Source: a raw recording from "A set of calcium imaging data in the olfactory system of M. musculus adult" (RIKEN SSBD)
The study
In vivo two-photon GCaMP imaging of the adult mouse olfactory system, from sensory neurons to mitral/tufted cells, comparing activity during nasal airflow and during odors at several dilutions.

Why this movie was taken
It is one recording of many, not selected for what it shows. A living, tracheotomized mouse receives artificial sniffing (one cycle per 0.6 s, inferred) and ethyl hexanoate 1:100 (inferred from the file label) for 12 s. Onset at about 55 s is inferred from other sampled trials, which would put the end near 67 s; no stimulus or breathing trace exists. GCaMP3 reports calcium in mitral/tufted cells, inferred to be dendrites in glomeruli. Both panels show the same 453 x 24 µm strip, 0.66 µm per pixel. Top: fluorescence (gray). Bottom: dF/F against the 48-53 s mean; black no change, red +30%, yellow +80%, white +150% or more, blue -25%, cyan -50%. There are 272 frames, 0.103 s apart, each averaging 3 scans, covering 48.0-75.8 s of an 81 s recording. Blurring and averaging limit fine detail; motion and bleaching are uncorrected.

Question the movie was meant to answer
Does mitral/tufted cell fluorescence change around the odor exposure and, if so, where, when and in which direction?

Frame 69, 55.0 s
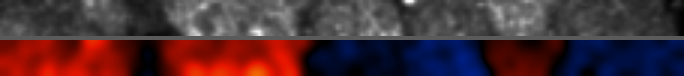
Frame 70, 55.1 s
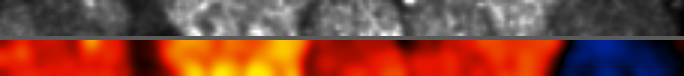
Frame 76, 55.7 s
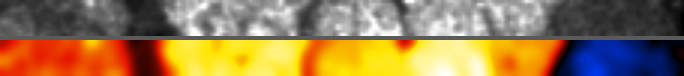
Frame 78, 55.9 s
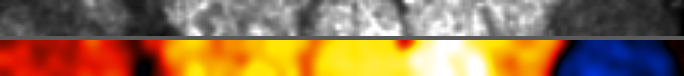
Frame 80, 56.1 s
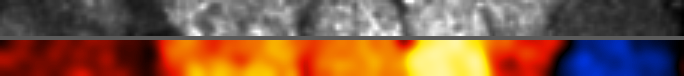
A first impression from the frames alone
One glomerulus responds at once, falls silent during odor, loses its airflow response, then overshoots late. Seen: mitral/tufted calcium rises by 55.0 s, peaks near +90-100%, is near its mean by 58.4 s and about 12% below by 62.6 s with almost no sniff modulation. Sniff-paced peaks return from about 70.8 s and reach about +45% by 75.6 s, several times the pre-odor airflow peak; even the late trough is near +28%. Neighbours stay excited while it is silent and low while it overshoots, so bleaching or a common focus shift fits poorly. Inference: highly sensitive sensory neurons or their axons may stop firing at high ester concentration and be re-excited as residual odor dilutes, so the glomerulus responds only within a concentration window. Rivals are adaptation followed by rebound, strong feedback or interglomerular inhibition, and disinhibition by the now-quiet neighbours. My notes say three further trials repeat the sequence.

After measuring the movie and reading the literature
Odor-silenced glomerulus rebounds seconds after the odor ends
In one of six glomerulus-like regions of one mouse, in four of four trials, mitral/tufted cells respond at once to a strong fruity odor, fall silent within about five seconds while the odor is still on, stay silent about three seconds after it ends, then become more active than before; a similar sequence is already published, and its cause was not tested here.

What decides the cause could not be tested: no lower dose, blank, odor measurement or sensory-axon recording was available.

What is seen is firm but narrow: one of six regions, in four of four trials of one field. This glomerulus, second from the left, is among the first to respond (54.9-55.1 s; alone in one of four trials), peaks within about three sniffs, decays with a time constant of 1.5-1.7 s, and is below baseline by 58.9-59.8 s. Every frame from 62 to 69.5 s is below the pre-odor mean in all four trials. In the main movie sniff modulation falls from 8.5% to 2.1% late in the odor and 0.6% just after it. Recovery starts at 69.8-70.3 s, about 3 s after the inferred odor end, and late peaks reach +63 to +79% against pre-odor maxima of +10 to +13%. Neighbors do not share this, shifts are below 0.3 native pixels, and there is no meaningful saturation or frame repetition. Averaging three scans cannot produce it. The excerpt stops at 75.8 s, so the end of the overshoot is unseen. Loss of airflow modulation also occurs in other glomeruli.

The closest result I opened is PMC11633753. A strong ester makes the most sensitive glomerulus adapt fully, fall below baseline, and rebound long after the stimulus. The same adaptation is in sensory axons and survives GABA-B and D2 blockers, and the authors model it as depolarization block. I favor that cause here, at about 60%. One mismatch counts against it: there the blocked glomerulus lagged others and had a smaller peak at strong dose, while here it is among the earliest. Inhibition with rebound, or transduction adaptation, is not excluded. Release from the visible neighbors fits poorly, because they drop about 3 s before recovery begins.

What may be left as new is sniff timing. In four of four trials the returning peaks lead the glomerulus's own airflow peaks by 60-71 degrees at 70-72 s and 37-46 degrees at 74-75.8 s. Two neighbors shift the same way, leaving a net lead of 20-57 and then 16-28 degrees. Simulated trend artefacts did not reproduce it. Residual odor in the nose could explain the lead, but so could changed excitability. A gradual return to airflow timing holds, net of neighbors, in only three of four trials; trial 9 goes the other way. The dataset's own paper was not reachable and may plot these traces.

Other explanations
(a) Feedback or intraglomerular inhibition, then rebound: about 17%. For: it can give a burst, undershoot and overshoot. Against: silence outlasts odor by about 3 s in 4 of 4 trials; in the closest paper the adaptation was in sensory axons and survived GABA-B and D2 block. Not tested here.
(b) Inhibition by active neighbors, then disinhibition: about 8%. Against: C, D and E drop below baseline at 66.9-67.4 s in 4 of 4 trials but B starts to recover at 69.8-70.3 s and keeps rising while they are nearly flat. Slow inhibition or unseen glomeruli remain possible.
(c) Transduction adaptation with rebound, without spike failure: about 13%. The 1.5-1.7 s decay over several sniffs suits it; the fall below baseline and large overshoot suit it less. Not excluded.
(d) Motion, focus, bleaching, saturation, averaging or display: about 2%.
The first reader's stricter claim, that residual odor diluting in the air re-excites the glomerulus within a concentration window, is a sub-case of the main explanation and cannot be separated here from recovery inside the neurons. Glomerulus A stays +8-10% after odor without clear odor-sized sniff peaks, which gives it little help.

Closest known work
PMC11633753 (opened). Same: two-photon GCaMP of mitral/tufted glomeruli in urethane-anesthetized mice; strong ethyl tiglate makes the most sensitive glomerulus adapt completely and fall below baseline (index 1.15±0.04), then rebound 'long after the stimulus ends' (1.35±0.28 dF/F), later for stronger stimuli; same adaptation in sensory axons, unaffected by GABA-B and D2 blockers; modeled as depolarization block. Hexyl acetate also gave a drop below baseline; five other odors did not. Differs: ethyl hexanoate, artificial sniffing, GCaMP3; there the glomerulus lagged others and had a smaller peak at strong dose, while here it is among the earliest. The passages read showed no airflow-response or sniff-phase analysis; the whole paper was not read.
PMC4585128 (not opened; abstract): 30 s odor, habituation attributed to reduced peripheral input; no rebound in the part seen.
PMC9757753 (not opened; Tadres 2022, from the reference list): depolarization block in olfactory sensory neurons, by its title.
PMC3578271 (not opened; abstract): juxtaglomerular neurons that signal odor offset, another cell type.

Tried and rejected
Lateral motion and texture; duplicated frames and saturation; display scaling, by comparing panels (same sequence, different amplitudes). B as the first glomerulus: alone in 1 of 4 trials, tied in 3 of 4. Steady slide of sniff timing to airflow values: failed net of neighbors in trial 9, so my earlier averaged statement was narrowed. Trend artefact in the phase fit: simulated, not found. Amplitude as cause of the phase lead: amplitude grows while the lead shrinks or stays flat, opposite to a simple larger-is-earlier effect after odor, and pre-odor amplitude and phase correlate weakly (r=0.21 over 20 windows, narrow range), so not excluded. Phase against A is too variable after odor (SD 13-26 deg). B's phase at 67.8-70 s ignored because amplitude is near noise.

